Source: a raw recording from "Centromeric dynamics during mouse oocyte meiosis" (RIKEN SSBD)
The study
Confocal time-lapses of mouse oocytes in meiosis, covering SUMO, PIAS ligases, Sgo2 and PP2A at centromeres, and centromeric cohesion.

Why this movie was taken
It is one of several recordings of oocytes expressing a kinetochore-targeted fusion. Here it is mEGFP-Rec8f-mCherry-CENP-C: two fluorescent tags joined by what is, by its name, a cleavable Rec8 fragment. Other recordings use a version named non-cleavable (nc), apparently for comparison. If the linker were cut, the two tags could behave differently. Left panel: fluorescence, a maximum projection of only 5 planes 3.9 µm apart, so spots between or outside planes can be missed; green is mEGFP and magenta mCherry, so overlap looks white (channel assignment is probable, not certain). Right panel: transmitted light, middle plane only. 165 frames, about 2.03 min apart, 0 to 332.7 min from the start of filming; the meiotic stage at the start is not recorded. Field 35 µm, 0.138 µm per pixel. Whole-field jumps are probably the microscope re-centring. Images are smoothed, gamma 0.8, with fixed contrast per channel; bleaching is uncorrected, so fading alone is ambiguous.
Question the movie was meant to answer (inferred): do the mEGFP and mCherry signals at kinetochores change relative to each other during meiosis, and if so, when and where?

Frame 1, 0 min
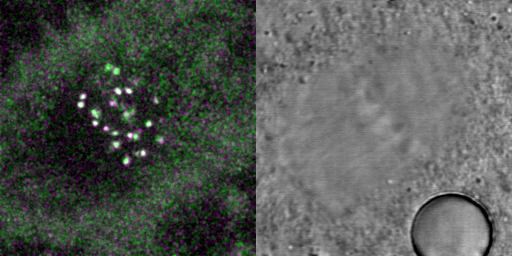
This is a mouse oocyte in meiosis, in which a spindle must pull chromosomes apart without breaking every link between them at once. In meiosis I, homologues are held together as bivalents by Rec8-cohesin along their arms. At anaphase I, separase cuts arm Rec8, while Sgo2-PP2A is known to protect centromeric Rec8 by keeping it dephosphorylated, so sisters stay paired until meiosis II. The sensor uses CENP-C to anchor a Rec8 fragment at kinetochores. Cutting the fragment should free mEGFP and leave mCherry behind, so a fall in mEGFP relative to mCherry would report cleavage there.

The oocyte has already lost its nuclear envelope and built a spindle: a smooth, organelle-poor zone excludes the granular cytoplasm, with faint chromosomes banded across its middle. Roughly thirty kinetochore spots, some paired, cluster around that band, suggesting late prometaphase or metaphase, probably of meiosis I. A full meiosis I set would be about 40 fused sister kinetochores, so the sparse planes probably miss some. Most spots carry both tags, so the sensor appears largely intact. The unequal ratios between spots may reflect noise or movement between channels rather than local cleavage. A haze in the cytoplasm outside the spindle also carries both tags, probably fusion not bound to kinetochores. The large droplet is probably oil left from microinjection.

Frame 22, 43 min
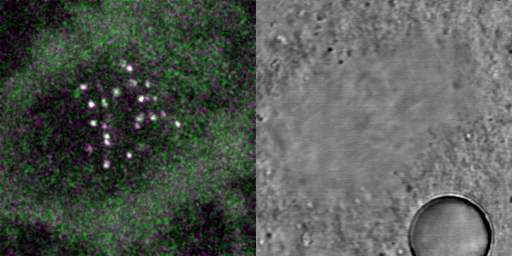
The oocyte probably enters anaphase I between 41 and 43 min. Until 41 min the kinetochores reshuffle within a single cluster at mid-spindle, changing neighbours without net poleward progress, as expected of bivalents held under tension by intact arm cohesin. At 43 min they form two loose groups whose centres lie about 8 µm apart, on either side of a sparse central gap and set apart along the long axis of the organelle-free spindle zone. This fits homologues starting to part after APC/C activation released separase to cut arm Rec8, although neither enzyme is seen here. Continued poleward movement would confirm it, since sparse planes could mimic a gap.

The set's pooled mEGFP/mCherry ratio, steady at 1.0–1.25 in display units until 41 min, dips to 0.9 at 43 min, and several spots look dimmer in mEGFP. That may be the first sign of sensor cleavage, coinciding with the split. However, many spots keep both tags and ratios already varied between spots, so a drop this small in a single frame cannot separate partial cleavage from noise.

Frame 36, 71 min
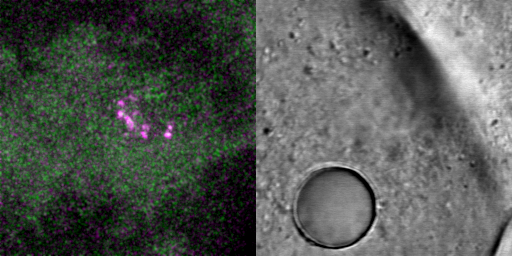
The oocyte carries out anaphase I, and its kinetochores lose mEGFP as the homologues part. The two kinetochore sets move fast, from about 8 µm apart at 43 min to 16 µm at 45 min and 19 µm at 47 min, then slow to about 30 µm by 59–61 min. From 49 to 65 min a straight line crosses the spindle midway, probably the microtubule overlap of the midzone. By 71 min only one set is in view, compact, and the spindle's clear zone is largely out of the focal plane, so this frame does not show how far division has gone.

Most kinetochores lose mEGFP while keeping mCherry. The pooled ratio falls from 0.9 at 43 min to 0.6 at 45 min and 0.4–0.5 by 49 min, then stays low; both sets lose it. The loss thus spans about three frames and coincides with the fast phase of separation. Bleaching cannot explain so sharp a step after 40 steady minutes, and the cytoplasmic haze, which carries both tags, keeps its ratio. In recordings of the non-cleavable sensor the ratio stays flat through anaphase I, so cleavage, presumably by separase, is the best reading. Loss at kinetochores need not mean lost sister cohesion: CENP-C may hold the fragment beyond Sgo2-PP2A's protection.

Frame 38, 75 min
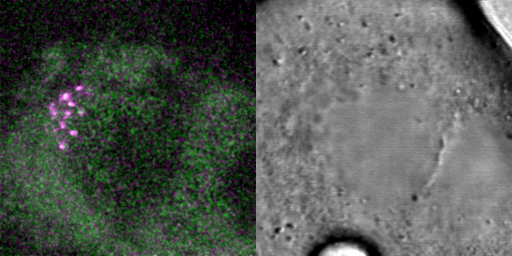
The oocyte is probably still in late anaphase or early telophase I, with its spindle intact. The organelle-free zone is broad at 75 min, and an irregular line about 12 µm long crosses it, with clear cytoplasm on both sides. This is probably the midzone where antiparallel microtubules overlap, now bent rather than straight; ingressing membrane is a less likely reading. No polar body or furrow is visible.

The visible kinetochores sit at one end of the zone, about 16 µm from the line, which matches half the earlier 30 µm separation, so the set has gone no further poleward. Which of the two sets will stay in the egg cannot be told from this view. The spots stay mCherry-rich with little mEGFP, while the haze in the surrounding cytoplasm still carries both tags, so the sensor at kinetochores shows no sign of recovery.

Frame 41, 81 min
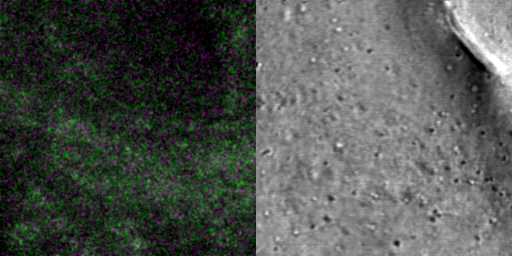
The oocyte gives no evidence of a new meiotic step here. At 81 min the kinetochores, spindle zone and droplet all vanish within one frame and evenly granular cytoplasm replaces them, so the microscope has probably moved to another region; disassembly would not remove the droplet.

Up to 79 min the followed kinetochore set holds as a loose arc roughly 9 µm across. Until 77 min it stays about 16–18 µm from the central line, so spindle elongation has probably plateaued. That line looks straighter at 77 min, and a weak band of haze seems to run along it between two darker halves of the spindle. This still fits a midzone, but cytoplasm or membrane starting to divide the spindle becomes somewhat more plausible. No furrow is visible at the cell edge.

The kinetochores remain mCherry-rich through 79 min, with at most an isolated spot carrying mEGFP, so the sensor signal has not recovered. The 81 min frame says nothing about cleavage.

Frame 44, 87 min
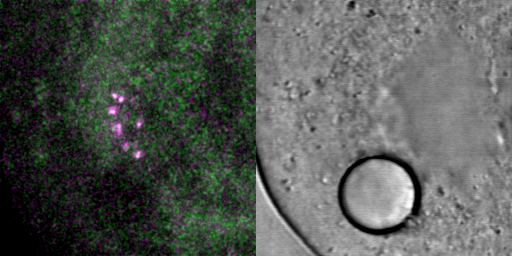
The oocyte is probably still in late anaphase or telophase I, and its return to view confirms that the disappearance at 81 min was microscope movement. Until 85 min the field shows only granular cytoplasm and edges; at 87 min seven or eight kinetochores reappear at one end of the organelle-free zone. They span about 8 µm and lie about 16 µm from the central line, so neither spindle elongation nor set width has clearly changed. Pale lumps beside them are probably the chromosomes.

The line is now broken into segments with granules close by, which makes cytoplasm invading between spindle halves, or new membrane, somewhat more plausible. A degrading midzone is possible too, and no furrow is visible.

A cell boundary lies on the kinetochores' own side, about 17 µm away. This spindle therefore has cytoplasm behind at least one pole, and which set is the egg's remains open.

The kinetochores stay mCherry-rich, at about half their pre-anaphase ratio; the pale cores of some suggest residual mEGFP, with no clear recovery.

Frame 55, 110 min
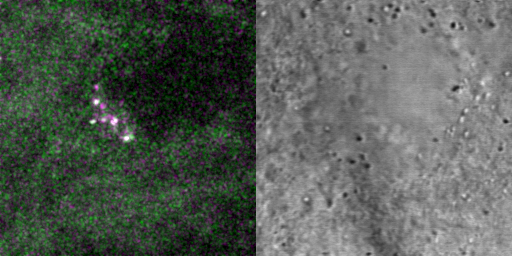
The kinetochores are gradually regaining intact sensor as the oocyte leaves anaphase I. Their pooled mEGFP/mCherry ratio is still about half its starting value at 87–91 min, reaches about 0.7 at 99–103 min and 0.8–0.9 by 105–110 min. Individual spots differ: several carry strong mEGFP from 101 min while others stay mCherry-rich, and dimming at 105 min affects both tags. A cut sensor cannot be rejoined, so newly made or uncut cytoplasmic fusion has probably loaded at kinetochores. Its survival there suggests separase activity has fallen; in mouse oocytes, re-inhibition at meiosis I exit is reported to depend mainly on cyclin B1-Cdk1 (PMC12436617). The return also argues against bleaching as the cause of the earlier mEGFP loss.

The set remains about 8 µm long beside the clear zone, which excludes the cytoplasmic haze, so no metaphase II plate is evident. By 110 min a row of granules, about 13 µm from the kinetochores, lies roughly where the central line was. This favours cytoplasm entering between the spindle halves, though the focal plane has shifted and no furrow is visible.

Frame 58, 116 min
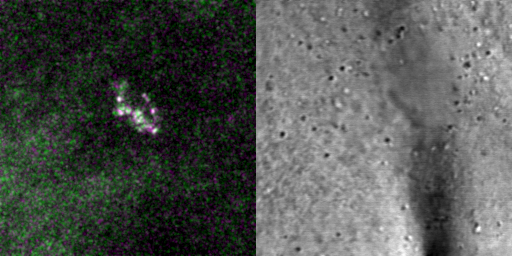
The spindle still joins two separated kinetochore sets, and both have reloaded intact sensor. At 112 min the partner set returns at the field's edge, about 30 µm away, so spindle elongation has plateaued since 59–61 min. The partner's kinetochores also carry mEGFP, so recovery is not confined to one side. By 116 min most spots in the followed set carry both tags, including many that were mCherry-rich, and the pooled ratio is back at its pre-anaphase level. This strengthens the case for fresh fusion loading with little separase activity left, although the focal plane changed too.

A pale line crosses the clear zone midway between the sets at 112 min, with cytoplasmic haze nearby. At 114 min it meets a dark boundary; by 116 min a dark wedge flanked by granular cytoplasm points at the clear zone. Cytokinesis is probably cutting in, but the wedge's abrupt appearance partly reflects refocusing, and completed division is not shown. The kinetochores form a looser arc about 9 µm long, not a metaphase II plate.

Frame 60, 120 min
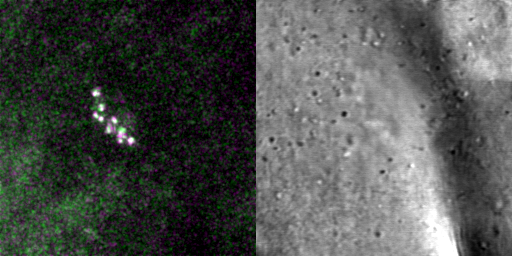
The oocyte's cytokinesis is probably advancing between its two kinetochore sets. The dark wedge that pointed at the clear spindle zone at 116 min joins a narrow dark line running past it by 118 min, where a rounded cell margin and an open cleft appear on the partner's side, and at 120 min a dark band lies between two granular cytoplasms. The band is probably the sloping, out-of-focus wall of the furrow. It does not show closure: the clear zone is hard to see in this plane, and the spindle could still pass above or below it.

The kinetochores change from a loose, open arc at 118 min into a narrow row about 9 µm long, roughly parallel to the band and some 8 µm from it, with pale lumps, probably chromosomes, alongside. A metaphase II plate could be starting to form, but a telophase set seen edge-on would look the same.

Some spots are mCherry-rich at 118 min, yet nearly all carry bright mEGFP by 120 min. As a set they hold close to the pre-anaphase ratio, with no sign of renewed cleavage.

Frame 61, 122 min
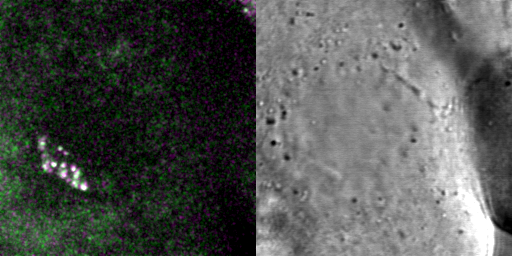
The spindle still joins the two separated kinetochore sets. With the field and probably the focal plane changed, the followed set again sits at one edge of a broad organelle-free zone, and a thin line about 10 µm long crosses the zone's far side roughly 16 µm away. Spots at the field's corner, about 33 µm from the set, are probably the partner set, which puts the line midway, as expected for the midzone or a narrow division plane. The dark boundary lies beyond the line, nearer the partner, so it probably marks sloping cell surface or furrow, and abscission is not shown.

The set broadens from a narrow row into a 9 µm band two or three spots wide. This more likely reflects a new view than chromosome movement, and weakens the case for a metaphase II plate.

Most spots keep both tags, with small differences between neighbours, so sensor recovery holds without visible renewed cleavage.

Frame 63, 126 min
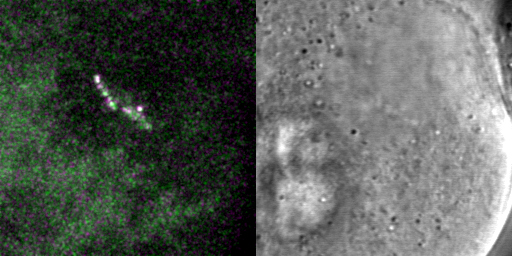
The oocyte still holds its separated kinetochore sets across the spindle remnant. At 124 min the dividing line, now about 12 µm long, remains roughly 16 µm from the followed set, so elongation stays on its plateau. By 126 min, after the field and probably the focal plane shift, that line is lost. A smooth curved boundary instead closes the clear zone at about the same distance from the kinetochores. It is probably egg membrane along the division plane, which fits cytokinesis advancing, but the partner set is out of view and a remaining bridge cannot be excluded.

The kinetochores change from a 9 µm band two or three spots wide into a single, gently curved row of similar length. Tilt or focus could produce this, as at 120 min, so it does not establish a metaphase II plate.

Most spots still carry both tags, though dimmer, and some lean toward mEGFP. The dimming affects mCherry too, arguing for a focus effect rather than renewed cleavage.

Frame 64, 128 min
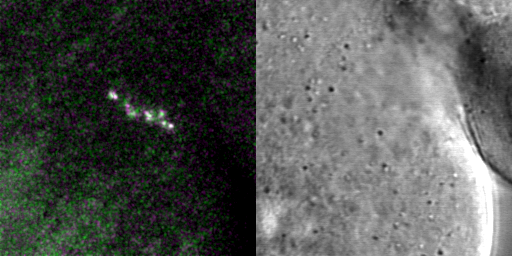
The oocyte's division plane is now clearer: two cytoplasms probably face each other across closely apposed membranes. The smooth boundary seen at 126 min narrows into several fine parallel lines where it meets a dark, granular body, with an open cleft at one end. This supports cytokinesis around the spindle remnant, and the body is probably the partner cell. The lines fade at their other end, where the clear zone meets the body, so the furrow may not be closed there. The boundary also appears several micrometres nearer the kinetochores, too abruptly to separate ingression from refocusing.

The kinetochore row keeps its 9–10 µm length but turns by roughly 15° and becomes clumpier. Either the chromosomes or the viewing plane tilted, so a metaphase II plate is still not shown.

Most spots carry bright mEGFP and mCherry again, which supports focus as the cause of the dimming at 126 min. The sensor shows no renewed cleavage.

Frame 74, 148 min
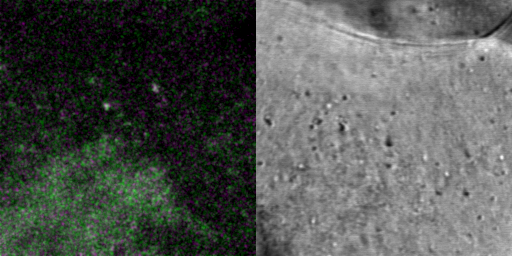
The chromosomes of the followed cell are probably entering prometaphase II, which mouse oocytes are known to reach without an intervening interphase. The compact kinetochore row loosens by 132 min, is two or three spots deep at 134 min, and forms an open arc by 138 min. By 142 min it is a ring-like scatter about 11–13 µm across. The progressive spread fits chromosomes dispersing as the old spindle reorganises, although a disc turning face-on would look similar. Some spots now lie in close pairs, possibly sister kinetochores becoming separate units; single chromosomes cannot be traced here.

From 132 to 142 min fine membrane lines separate this cytoplasm from a rounded dark body, with clefts at both ends. The body is probably the other product of the division, nearly or fully cut off, but no kinetochores are seen inside it yet. At 146 min three cell outlines meet at one junction, so an additional lobe or fragment cannot be excluded.

Most kinetochores keep both tags through 144 min, with variable ratios, so no renewed cleavage is evident. At 148 min only two or three faint spots remain, but the boundary has shifted too, so stage or focus movement, not kinetochore loss, is the likely cause.

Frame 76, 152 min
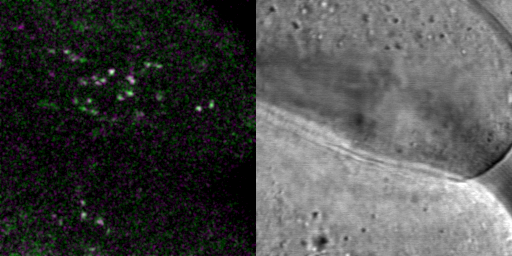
Both products of the first division keep their own kinetochore set, now in separate cytoplasms. At 150 min, after the stage or focus shifts, about twenty kinetochores appear in a rounded dark body and a second group, the followed set, lies across the membrane lines. The missing kinetochores at 148 min were therefore a loss of view. This body is the partner cell. It is probably the one seen beside the followed cell at 132–142 min, though the view passed through a three-way junction at 146 min, so their identity is not certain. The two sets lie roughly 20 µm apart in projection, closer than the 33 µm at 122 min, as if the old spindle no longer holds them apart; tilt could shorten the distance too. The membranes lie closely apposed, with an open cleft where the cells meet, although a thin bridge out of plane cannot be excluded. The body exceeds 24 µm without closing in view, large for a mouse polar body, so which side is the egg is uncertain and division may have been unusually equal.

The partner set spreads over about 20 µm, with strings and close pairs and outlying spots rather than a plate. That fits chromosomes dispersing, probably toward a prometaphase II-like state.

Many kinetochores in both cells keep both tags, with some mEGFP-leaning, so no renewed cleavage is evident.

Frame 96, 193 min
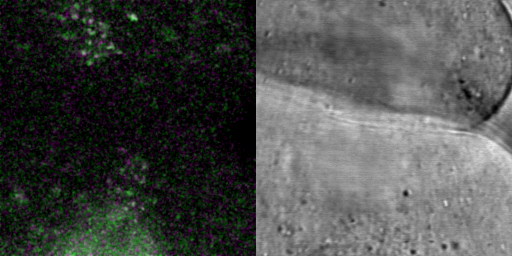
The chromosomes of the partner cell (the rounded body) appear to be congressing, as expected in prometaphase II when a new spindle gathers dispersed chromosomes. Their kinetochores are strung over roughly 20 µm at 152 min and gather mainly between 166 and 179 min. By 183–191 min most occupy a patch about 10 µm long and 5 µm deep; at 193 min the field edge cuts the patch. Several outliers remain 7–15 µm away, so alignment is incomplete, and the patch is several spots deep rather than a clear plate. Tilt could contribute to the compaction.

The other set, partly visible again by 172 min, lies dim and scattered about 8 µm inside its own membrane at 193 min. Smooth, organelle-poor cytoplasm surrounds it, perhaps a forming spindle. The apposed membranes hold throughout, consistent with completed or nearly completed division.

Most kinetochores keep both tags, some leaning toward mEGFP: no renewed cleavage, consistent with low separase activity before anaphase II. A diffuse patch deeper in the other cell carries both tags in the same proportion as the cytoplasmic haze seen since the start, so it is probably that cell's unbound fusion rather than droplet autofluorescence.

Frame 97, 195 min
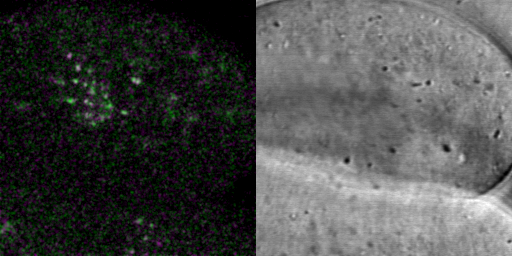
The partner cell's chromosomes held their partly congressed arrangement over these two minutes. The field shifted by about 9 µm, and the kinetochore patch, its nearby outliers and the apposed membranes moved together, so this is not chromosome migration. The patch is still about 9–10 µm long, lies roughly 6 µm inside the dividing membrane and sits in smooth, organelle-poor cytoplasm, probably a forming spindle. With outliers remaining and several spots across its depth, it still fits prometaphase II better than a finished plate.

The partner cell's outer surface is now in view, 20–26 µm from the dividing membrane, while the cell extends more than 35 µm along it. It is therefore a broad cap, which makes an oversized first polar body more plausible, although an unusually equal division remains possible.

Its kinetochores mostly carry both tags; a few lean toward mEGFP and one toward mCherry, within earlier variation. Only a few scattered spots of the other set are visible. Neither set shows renewed sensor cleavage.

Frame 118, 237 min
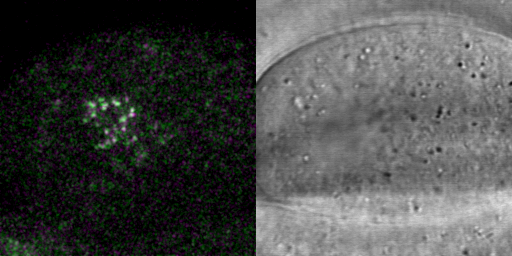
The partner cell's chromosomes probably finish most of their congression over these 42 minutes. Their kinetochores cover about 9–10 × 7 µm from 207 to 223 min, with one outlier about 8–9 µm away until 217–219 min. No clear outlier remains by 221–223 min, and at 231–237 min the spots form an open ring or C about 7–9 µm across. A face-on metaphase II plate, or the belt in which chromosomes gather at the rim of the forming spindle's equator, known from meiosis I in mouse oocytes (PMC12457643), would look like this. Tilt could mimic some of the compaction, and the outlier may simply have left the planes. The set never splits in two, so anaphase II has not begun.

Both corners of this cell come into view at different times, making it a cap roughly 36 by 24 µm, still consistent with an oversized polar body.

Its kinetochores keep both tags, with mEGFP strong at most by 237 min: no renewed sensor cleavage, as expected if separase stays inhibited. The other set is mostly out of view.

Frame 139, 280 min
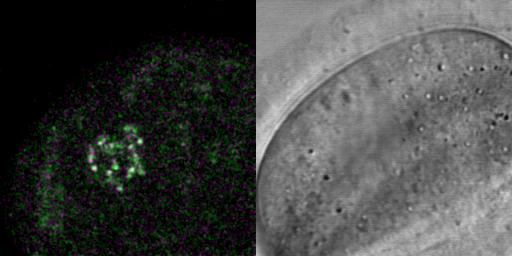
The partner cell's chromosomes are probably settling into a belt around the spindle, seen nearly pole-on. From 237 to 252 min their kinetochores still form a ragged C or filled patch. By 260–266 min most lie around the edge, and at 272 min they make an almost empty-centred ring 7–8 µm across. In mouse oocytes, chromosomes are known to gather in such a ring around a core of microtubules before completing the plate, which fits here, though microtubules are unlabelled. At 280 min several spots lie inside a less even ring, so either alignment is unfinished or the view has tilted.

The dividing membrane turns by roughly 25°, suggesting the whole cell rotated, and a cleft stays open at its corner until at least 272 min. The kinetochores do not part into two sets, so anaphase II is not visible.

Both tags persist at most kinetochores. Brief mCherry-leaning spots at 252 min give way to strong mEGFP by 272–280 min, arguing against renewed cleavage and for continued inhibition of separase, probably in metaphase II-like arrest.

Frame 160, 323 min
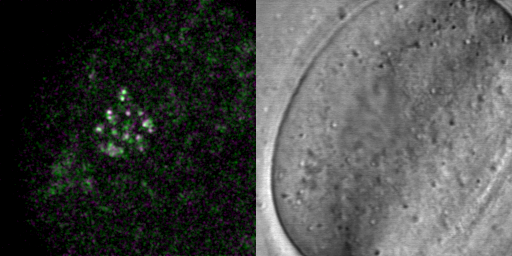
The partner cell's chromosomes stay gathered but do not settle into a stable plate or part in anaphase II. Their kinetochores form an open oval ring at 288–294 min, fill in by 300 min, break into clumps at 308–316 min, and end as a scattered patch. The overall size barely changes, at about 8 × 6–7 µm. This fits chromosomes still shifting on a prometaphase II spindle, so the earlier idea of steady settling into a belt is weakened; tilt could also produce the alternation. A close pair about 1 µm apart at 323 min may be sister kinetochores.

The dividing membrane turns a further 25° or so, and the group's protruding end turns with it, suggesting the whole cell is rotating.

The kinetochores keep both tags throughout. Individual spots vary, but the set's pooled ratio stays at 1.2–1.3 from 300 to 321 min and is 1.1 in the single frame at 323 min, within its usual scatter. Nothing resembles the coordinated loss of anaphase I, consistent with restrained separase. The diffuse patch near the cell's end overlies a granule cluster and carries both tags in about the same proportion as the cytoplasmic haze, so fusion trapped near granules is more likely than autofluorescence.

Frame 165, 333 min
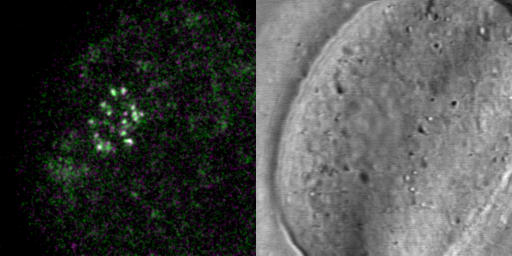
The partner cell ends the recording with its chromosomes still gathered in a prometaphase II-like group and no sign of anaphase II. Its kinetochores rearrange between open and filled patterns within about 8–9 µm, and at 333 min form an uneven oval with clumps and a few close pairs, possibly sisters. Smooth, lumpy cytoplasm surrounds them, probably chromosomes on a spindle. They never part into two sets, although single chromosomes cannot be followed and tilt may add to the shuffling.

From 325 to 333 min most kinetochores carry clear mEGFP with mCherry, at a pooled ratio of 1.2–1.5, so the lower value at 323 min was scatter, not the start of cleavage.

The sensor therefore shows one coordinated mEGFP loss, at anaphase I, then recovery on intact fusion and no comparable second loss. This fits a brief pulse of separase activity followed by renewed inhibition. Kinetochores with the non-cleavable version show no such dip in two other recordings, which supports cleavage as the cause, although separase itself is not seen here.

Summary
In meiosis I, separase is known to cut arm Rec8 so that homologues part, while Sgo2-PP2A protects Rec8 at centromeres. This oocyte began with roughly thirty visible kinetochores carrying both tags, clustered on a spindle in probable late prometaphase or metaphase I. The kinetochores started to separate at 41–43 min, were 19 µm apart at 47 min and about 30 µm by 59–61 min, then elongation plateaued. As they moved they lost mEGFP but kept mCherry: the pooled ratio halved between 43 and 49 min, as expected if separase cut the sensor. It stayed low until about 91 min, then climbed gradually to its starting level by about 116 min, probably as intact fusion loaded once separase activity had fallen. Cytokinesis apparently progressed from about 114 min, and closely apposed membranes separated two kinetochore sets by 150 min. The partner cell's chromosomes gathered from about 166 min into a group 7–10 µm across that shifted between rings and filled patches. That fits prometaphase II, with no anaphase II by 333 min.

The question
Yes, the tag ratio at kinetochores changes, and the timing is clear. In display units, mEGFP/mCherry is about 1.1 until 41 min, 0.9 at 43 min, 0.6 at 45 min and 0.4–0.5 from 49 to about 90 min. It then passes 0.7 at about 101 min and is back near 1.0 by 116 min. Both sets lose mEGFP and both regain it. No comparable loss follows through 333 min. Bleaching does not explain a step within three frames that later reverses, and the cytoplasmic haze, which carries both tags, keeps its ratio. Two recordings of the non-cleavable version stay flat through anaphase I, while a second cleavable recording shows the same dip and recovery. Cleavage at anaphase I, presumably by separase, is therefore well supported. Channel assignment is only probable, separase is not imaged, and sparse planes, refocusing and untracked spots prevent comparison between single kinetochores. Sister cohesion was not measured.

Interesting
1. Both kinetochore sets regain intact sensor over roughly 25 minutes, before division is visibly complete. CENP-C fusion may load or exchange as separase is inhibited again; in mouse oocytes that re-inhibition is reported to depend mainly on cyclin B1-Cdk1 (PMC12436617). I am confident of the recovery, less so of its cause. Photobleaching kinetochores, blocking translation and imaging securin and cyclin B1 would test it.

2. The partner cell, about 36 by 24 µm in view, is large for a polar body. The spindle may have divided too far from the cortex: mouse oocytes whose spindles fail to migrate, for example in DMSO, can form large polar bodies or two-cell-like eggs (PMC4074394). Injection or the droplet might have disturbed it here. I am moderately confident of the size, but not of which cell is the egg, and a three-way junction at 146 min leaves room for an extra lobe. Whole-cell volumes, spindle position and uninjected controls would test it.

3. The partner cell's chromosomes gather again and keep rearranging for over two hours. If it is a polar body, it may have enough cytoplasm to sustain a meiosis II-like spindle. I am fairly confident of the gathering, but tilt could mimic the ring changes. Labelled tubulin and DNA in dense stacks, with a cyclin B1 reporter, would test it.

